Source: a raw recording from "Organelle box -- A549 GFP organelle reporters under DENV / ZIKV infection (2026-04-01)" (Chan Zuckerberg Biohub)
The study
Live A549 human lung adenocarcinoma cells, each well carrying one GFP-tagged organelle marker (SEC61B, TOMM20, EEA1 or CLTA), were imaged in 3D every 6 h on a spinning-disk confocal, in uninfected, dengue-infected and Zika-infected wells.

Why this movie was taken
It is one of 17 dengue fields with the TOMM20 marker (wells B3, B4), collected alongside 16 Zika fields and 6 uninfected fields to compare organelles and cell form over time. This field is from well B4. Left: GFP-TOMM20 (mitochondrial outer membrane), maximum projection, which may not span the whole cell depth; gamma 0.7, and the brightest parts can saturate. Right: label-free phase, one plane, reconstructed from brightfield. 0.352 µm per pixel, so each panel is about 210 µm wide. Four frames at 0, 6, 12 and 18 h after the first; filming began a few hours after virus was added (exact delay and dose not given). No channel reports which cells are infected. Cells may move, divide or detach unseen between frames. There is no correction for bleaching, drift or focus. The field was not chosen for what it shows and may be uneventful.

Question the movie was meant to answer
Do the mitochondrial network, cell form or cell number change over 18 h in a dengue-exposed well, and if so, how and in which cells?

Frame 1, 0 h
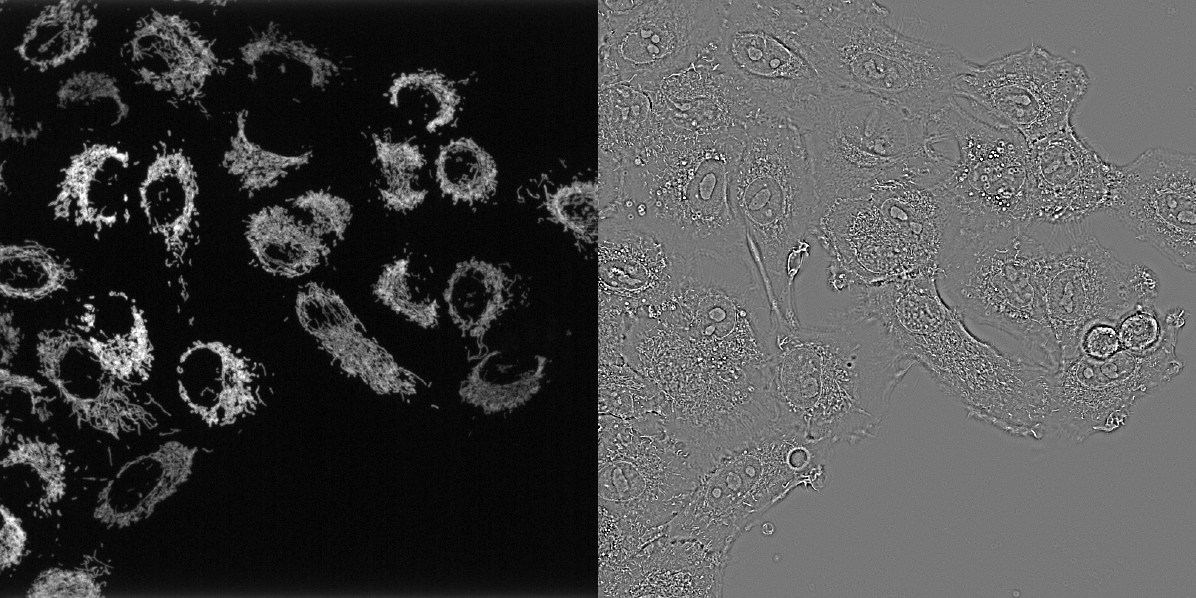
These A549 cells form a spread, adherent sheet with a free edge, and each carries a mitochondrial network outlined by GFP-TOMM20, an import receptor in the outer membrane. Mitochondria move along microtubules while fusion (mitofusins, OPA1) and fission (DRP1) set their length, so network shape reports that balance along with metabolic state and stress. Dengue replicates on remodelled ER, which contacts mitochondria. In other work, dengue NS4B elongated mitochondria by restraining DRP1, whereas the viral protease cleaved mitofusins, so infection could push the network either way.

At this first time point, a few hours after virus was added, most cells are flat, with intact nuclei and clear nucleoli. Their mitochondria gather around the nucleus in rings or one-sided crescents, leaving the thin outer cytoplasm sparsely filled. Network form already differs between neighbours: the elongated cell near the free edge keeps long, fine, aligned tubules, while several brighter cells hold shorter, thicker pieces. This is probably ordinary variation in reporter level, metabolism or cell cycle; it cannot identify infected cells. Two adjoining rounded cells near the edge show no matching bright network, perhaps because they sit above the projected depth. They could be a dividing pair or detaching, dying cells; later frames may help decide.

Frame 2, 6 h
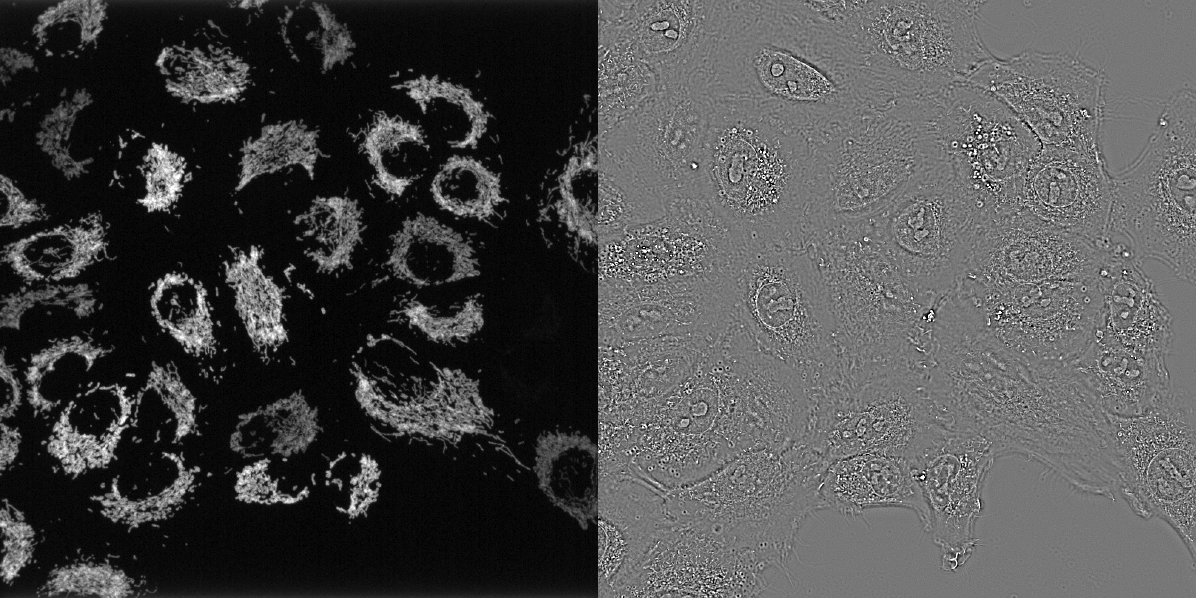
The sheet is closing its free edge: cells have spread and migrated into much of the open space, and more of them now occupy the field. Both division and arrivals from outside could contribute. The elongated edge cell, if it is the same one, has flattened into a broad lamella, and its long tubules fan toward the margin, probably along microtubules extending with the spreading cytoplasm.

The two rounded cells are gone. Near their position lie two adjoining flat cells with intact nuclei and almost no GFP-TOMM20, which fits daughters that respread after mitosis better than dying cells. Their missing network probably reflects low reporter expression, so height above the projected depth is no longer the favoured explanation.

Elsewhere mitochondria remain perinuclear rings and crescents, with fine tubules in some cells and short, thick pieces in others. Neither field-wide elongation nor fragmentation appears, so a dengue effect is not evident; infection could still be early, limited to some cells or absent.

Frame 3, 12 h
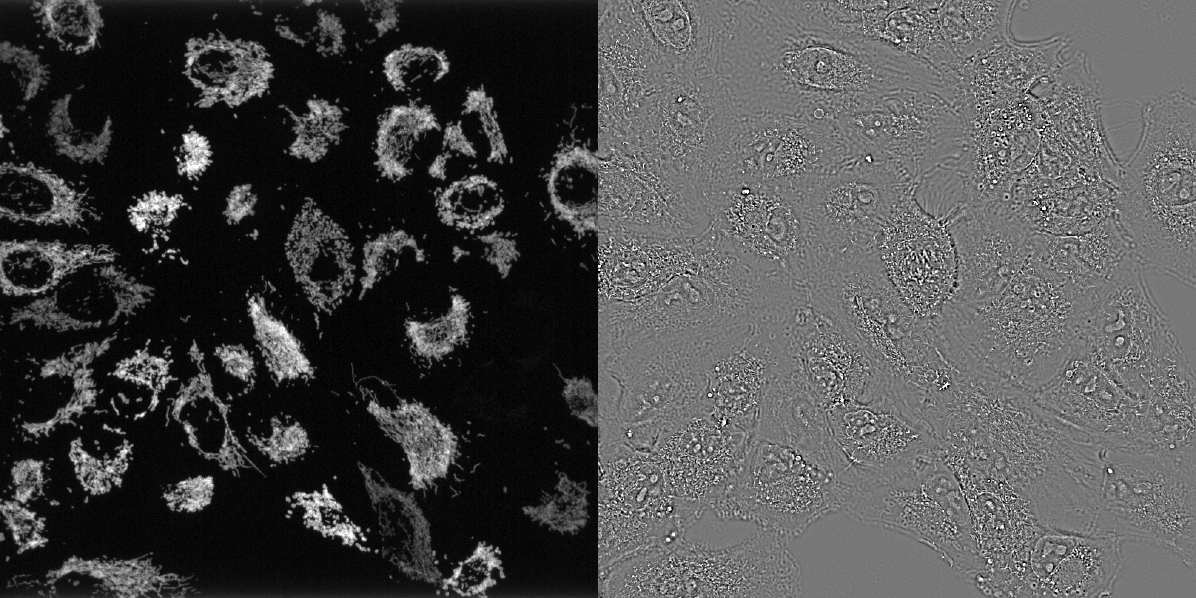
The sheet keeps filling in: open space has halved again, to about 6% of the field, and several smaller, compact mitochondrial networks now lie among the larger ones. This fits recent divisions plus crowding, though no division was caught and lineages are hard to trace across 6 h.

The clearest change is in one central cell, which is entering mitosis. It has drawn in to a thick oval tethered by retraction fibres, its nucleoli and nuclear outline can no longer be seen, and short rod-like bodies, most likely condensing chromosomes, fill the mitochondria-free centre. Its mitochondria are almost all short, separate pieces spread through the cytoplasm. In other cells CDK1-cyclin B phosphorylates DRP1 at mitotic entry and promotes this splitting, so that both daughters inherit mitochondria [PMC8595210]. Stress or infection could also fragment mitochondria, but would not explain the rods. Without a DNA marker the stage is not proven.

Its neighbours have not followed. One still sends long tubules down a narrow process, another keeps a dense, aligned bundle, and the probable former edge cell has gathered its fan into a compact mass as neighbours occupy the space ahead. Two bright cells beside the gap hold short, thick pieces, a form already present in some cells earlier. Fragmentation into scattered single pieces is therefore local, and no field-wide dengue effect is evident.

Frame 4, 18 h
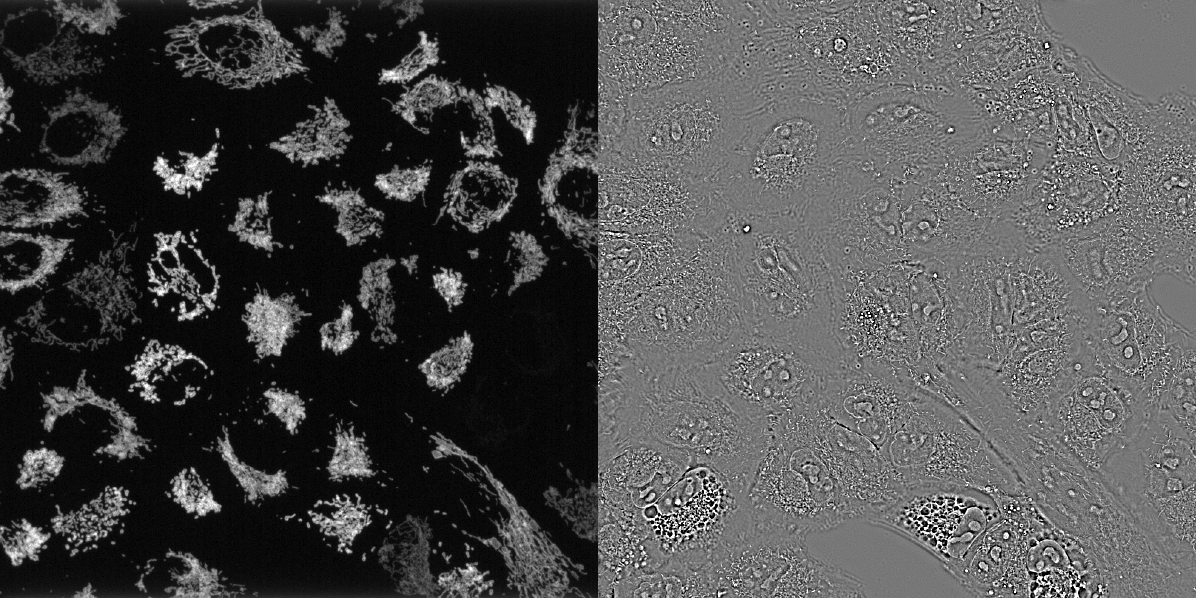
Three cells, two beside the remaining gap and one deeper in the sheet, have filled with round vacuoles since 12 h. Most vacuoles are about 1 to 3 µm wide, and they press into some of the nuclei. They look less dense than the cytoplasm, whereas nucleoli in the same plane look denser, so they are probably watery compartments rather than lipid droplets. This is the first strong candidate for a virus effect: in other work Zika, a related flavivirus, swells ER into such vacuoles before a paraptosis-like death [PMC6971992]. Swollen endosomes, macropinosomes or stress unrelated to virus could look similar, and no infection marker settles it.

The mitochondria of the vacuolated cells are mostly short or clumped, with the deeper cell's broken into separate pieces. Several unvacuolated neighbours also have short or clumped ones, and the two cells by the gap, if they are the bright pair seen there at 12 h, already had them before the vacuoles appeared. Short mitochondria therefore do not single out these cells. The dim cell wedged between those two keeps fine tubules and no large vacuoles, so the response is cell by cell.

Elsewhere the network has gone the other way. One cell at the top margin, compact at 12 h, now spreads long, branched tubules widely around its nucleus. A stretched cell, probably the former edge cell, draws its tubules out along its length, while the dense aligned bundle has rounded into a compact mass almost in place.

The fragmented central oval is gone. Adjoining nuclei and compact networks nearby fit a completed division, but daughters cannot be assigned. No field-wide mitochondrial shift appears.

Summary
These A549 cells position mitochondria along microtubules and set network shape through fusion and fission while the sheet spreads and divides. At 0 h, a few hours after dengue was added, most held perinuclear rings or crescents, varied between neighbours. By 6 h cells had filled half of the open space, and an edge cell fanned tubules into its lamella; two rounded cells had probably respread as low-expressing daughters. At 12 h the sheet was denser, and one central cell had drawn in with short, separate mitochondria and rod-like bodies, most likely condensing chromosomes, in place of a nucleus with nucleoli: very probably entry into mitosis. By 18 h that oval was gone and adjoining nuclei nearby fit division, though no division was caught. One cell at the top margin then spread long, branched tubules, the former edge cell stretched its tubules out, and three cells filled with vacuoles. Networks thus followed each cell's spreading, crowding and division.

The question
The movie answers partly. Cell number rises: by rough count, separate GFP-TOMM20 networks go from about 25 at 0 h to about 40 at 18 h, through division, arrival from outside, or both. Cell form changes as the sheet fills (open space falls from about 25% to 4%) and as three cells vacuolate (18 h). Mitochondria change cell by cell: fragmentation in the central oval (12 h), long tubules in a few cells (18 h), and more compact networks in many. No field-wide elongation or fragmentation appears. An uninfected field with the same marker also fills in, gains networks and compacts them, so those changes need no virus. Dengue cannot be credited with the rest, because no channel identifies infected cells; the vacuolated cells are only candidates.

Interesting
1. Three cells fill with vacuoles, mostly 1 to 3 µm wide, between 12 and 18 h, and some nuclei look indented. Their low apparent density suggests swollen ER, endosomes or macropinosomes rather than lipid. Two uninfected fields had no cell packed like this over 18 h, while another field of the same dengue well had one with a similar patch at 12 h. Dense, refractile granules are a different matter: a cell near the free edge already carried them at 0 h, and uninfected cells have them too. The vacuolation is clear; a viral cause is uncertain, with so few cells and fields. Stain for dengue envelope or double-stranded RNA, and look for such cells in the SEC61B and EEA1 wells.

2. One left-centre cell at 18 h has bright, thick, looped mitochondria with gaps between the strands, and a neighbour has chunky pieces. This could mean swelling, impaired fission or high TOMM20 expression. The shape is clear, its cause a guess. Test with a membrane-potential dye, DRP1 staining and untagged mitochondria.

3. Many networks become smaller as the sheet fills: the median area falls by about a third, from roughly 360 to 240 µm². In the uninfected field it also falls, from about 390 to between 240 and 290 µm². Crowding may pull mitochondria inward by shrinking spread area, and division adds smaller cells; either could mimic virus-induced clustering. Confidence is moderate, since touching networks merge in the count and thicker cells look compact in projection. Compare network area with local density across all fields, or confine cells on micropatterns.

